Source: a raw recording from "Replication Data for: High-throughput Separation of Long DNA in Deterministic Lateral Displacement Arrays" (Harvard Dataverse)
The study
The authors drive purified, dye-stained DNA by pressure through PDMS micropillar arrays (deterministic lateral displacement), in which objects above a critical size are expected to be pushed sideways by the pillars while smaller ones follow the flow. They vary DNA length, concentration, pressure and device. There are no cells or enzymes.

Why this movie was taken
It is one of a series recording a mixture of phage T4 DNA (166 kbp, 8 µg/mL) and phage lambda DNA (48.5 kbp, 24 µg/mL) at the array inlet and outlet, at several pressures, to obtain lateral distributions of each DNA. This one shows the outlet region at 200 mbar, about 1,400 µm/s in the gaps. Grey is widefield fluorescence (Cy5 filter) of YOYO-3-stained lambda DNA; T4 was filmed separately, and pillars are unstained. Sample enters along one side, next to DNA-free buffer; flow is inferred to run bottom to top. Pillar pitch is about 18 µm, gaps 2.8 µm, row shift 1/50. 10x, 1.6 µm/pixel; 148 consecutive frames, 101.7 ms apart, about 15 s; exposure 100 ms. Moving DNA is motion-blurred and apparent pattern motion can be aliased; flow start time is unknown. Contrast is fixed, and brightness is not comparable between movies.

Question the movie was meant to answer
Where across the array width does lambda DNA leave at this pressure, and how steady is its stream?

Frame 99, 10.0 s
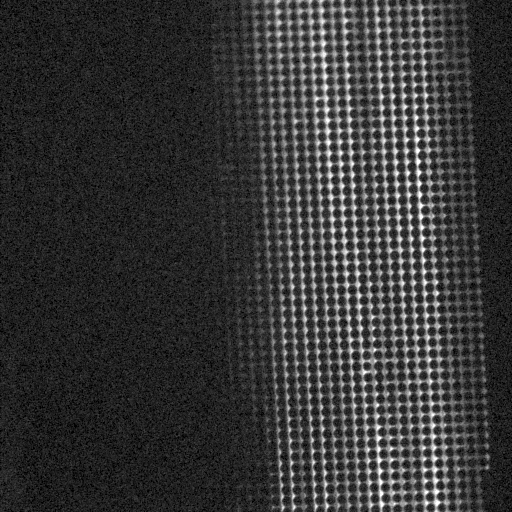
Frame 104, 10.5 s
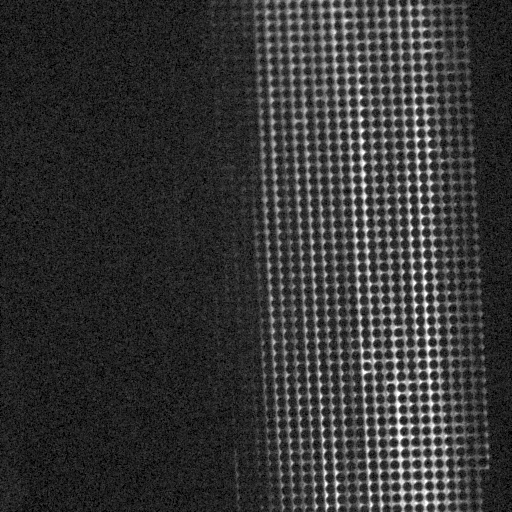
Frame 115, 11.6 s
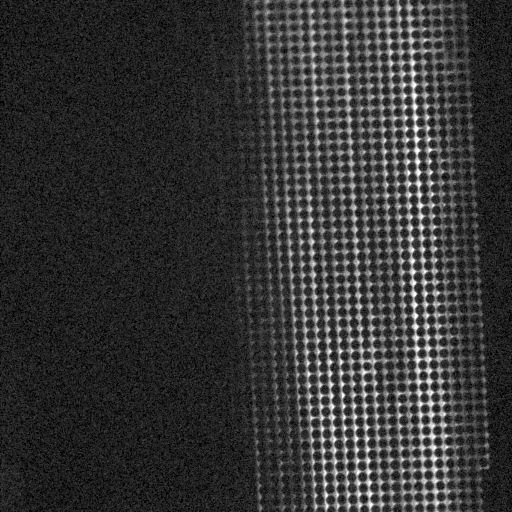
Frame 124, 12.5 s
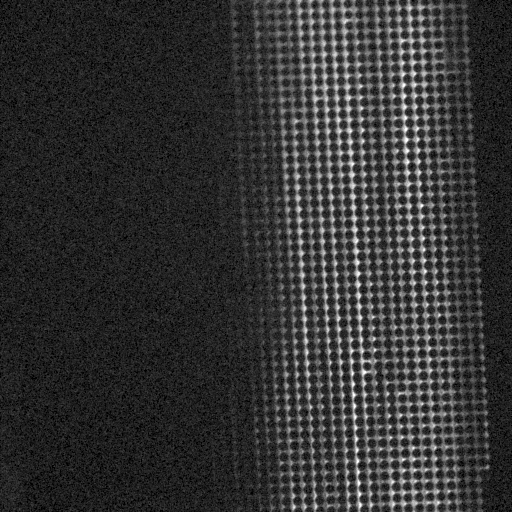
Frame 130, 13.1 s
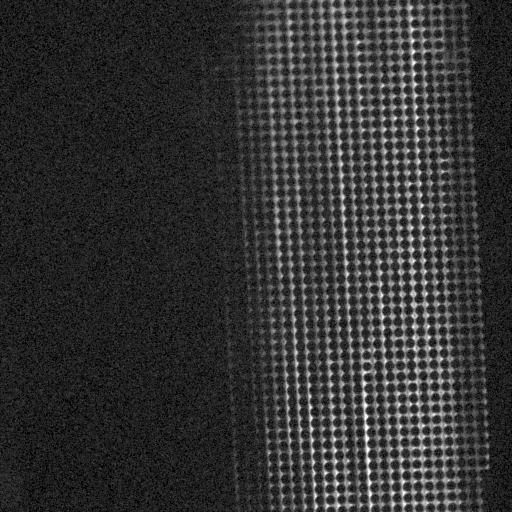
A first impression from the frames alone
Single-column strands keep their contrast over a length in which zigzagging DNA should have faded into the next column. Seen: narrow strands of lambda stay in one or two columns along nearly the whole field, about 40 rows, and the wallward neighbour does not visibly brighten at their expense. The notes call the mode undecided because the view covers less than one 50-row period. That holds for one object but not for a population. Established: in an ideal 1/50 array about one fiftieth of the flow in each gap passes to the next lane at every row. Inference: if a column's molecules were spread over all flow phases, roughly three quarters should have changed lane by the downstream end, as a gradual cross-fade. Its absence suggests that most DNA in these strands follows the pillars. Alternatives: the load sits only in the part of the gap flow not yet due to cross, the local flow runs along the columns (anisotropy), or changing supply hides the fade.

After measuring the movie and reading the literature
DNA packets mostly stay in one pillar lane
Near the outlet of a DNA-sorting pillar array, brightness packets of DNA mostly stayed in their own lane over 36 pillar rows in 5 of 5 movies, but no test could tell whether the pillars hold the DNA there or the liquid itself runs along the lanes.

What is missing comes first: no tracer, subcritical control or upstream field was on offer, so the cause is untested.

A displacement array sorts DNA by whether it follows the pillar columns or slips, about once per 50 rows, into the next column toward the feed wall. The first reader saw strands of lambda DNA keep their contrast and inferred that this DNA follows the pillars.

The observation holds in 5 of 5 movies, all of one field. A regression on upstream columns leaves 0.99 +/- 0.03 of the signal in the same column after 36 rows and passes 0.08 +/- 0.05 wallward; ideal zigzag is 0.72, and synthetic zigzag returned 0.75-0.77. All 5 strand traces keep their peak, but in 2 of 5 the wallward neighbour rises, by roughly 15-28% of the contrast in one. Isolated packets lose about a third of their excess. Late wallward signal is mostly inherited from upstream. Ratios of mean images give 0.0012-0.0026 column of drift per row in the interior, but up to 0.008 at the left edge, and an illumination-limited single-movie fit gave 0.0086. Some column groups pass 0.17-0.21. Crossing is therefore low, about 0.1-0.2 of ideal inside, and not zero.

The interpretation is less secure. Retention shows no detectable change with pressure or DNA length, yet lambda leaves nearer the feed wall as pressure rises, 0.31 of the width at 1000 mbar. By arithmetic from the stated geometry, more than half of ideal crossing must have occurred upstream. Retention here thus does not set the outlet position and may reflect local flow: array edges run along the columns for about 42 rows. Against that, my idealised network lets fluid cross 0.20-0.91 over 36 rows unless the view is a straight tail past the last step, so real bumping remains nearly as likely.

Could imaging produce it? Widefield depth-averaging and 100 ms blur mix depth and about 5 rows along the lane, not lanes; controls with the real signal recover zigzag. At 1000 mbar packets cross the view within a frame, so only lane identity is tested. The choice of one field, shorter than a 50-row period, could produce it, and is the leading rival.

The nearest paper is the source itself (PMC9611613), which gives outlet distributions. Left as new is a crossing figure for one field. Boundary and lateral-flow effects are known (PMC10603618; PMC11506467), as are intermediate modes (PMC12177873). It does not show that lambda is in displacement mode.

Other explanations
1. DNA really bumps here (first reader's reading), about 40%. For: measured transfer (0.08 +/- 0.05) is below every network case that starts at a step; T4 is expected to bump and looks alike; the paper reports lambda displacement. Against: same retention at 1000 mbar, where overall displacement is smallest, so crossing would have to be mostly upstream (untested).
2. DNA fills only the part of each gap not due to cross, about 10%. For: the view is under one 50-row period. Against: 4-row steps at four heights all keep 0.97-1.01 in the column in 3 of 3 lambda movies.
3. Bright clumps stay while a smooth background zigzags, about 4%. For: fluctuations favour bright packets; some mean-profile fits give up to 0.008 per row. Against: interior ratio fits give 0.0012-0.0026 in 3 of 3 pairs.
4. Artefact (supply changes, blur, aliasing, stray light from neighbours), about 1%. For: none measured. Against: controls recover zigzag.

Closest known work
Nearest opened: PMC9611613 (same data): lambda displacement as outlet averages; left as new is only a lane-level crossing figure for one outlet field. PMC12177873 (opened, passages): simulated rigid particles zigzag, bump or take intermediate angles; no DNA, no lane measurement. PMC10603618 (opened, passages): geometry and boundaries may introduce a lateral flow component, and flow inside DNA waves differs from bulk; supports the flow rival, not lane retention. PMC11506467 (opened, passages): uncorrected side walls disturb flow in displacement arrays; cells, not DNA. PMC10893274 (search result only, not opened): DNA waves in pillar arrays. Not opened outside this open collection: work on array anisotropy.

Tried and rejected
Single-movie mean-profile shift: 0.0086 per row in the main movie fits 0 and 0.02 equally badly; replaced by ratios between movies. Raw lagged covariance suggested delayed wallward transfer; the delay is already present at 2 rows. Burst of crossing just above the wall step: not seen in rows 44-40. T4 fields as flat field: not used, different filter. Exit effect in the network: does not reach zero alone. First mean-fit script failed. Inlet movies were not on offer.

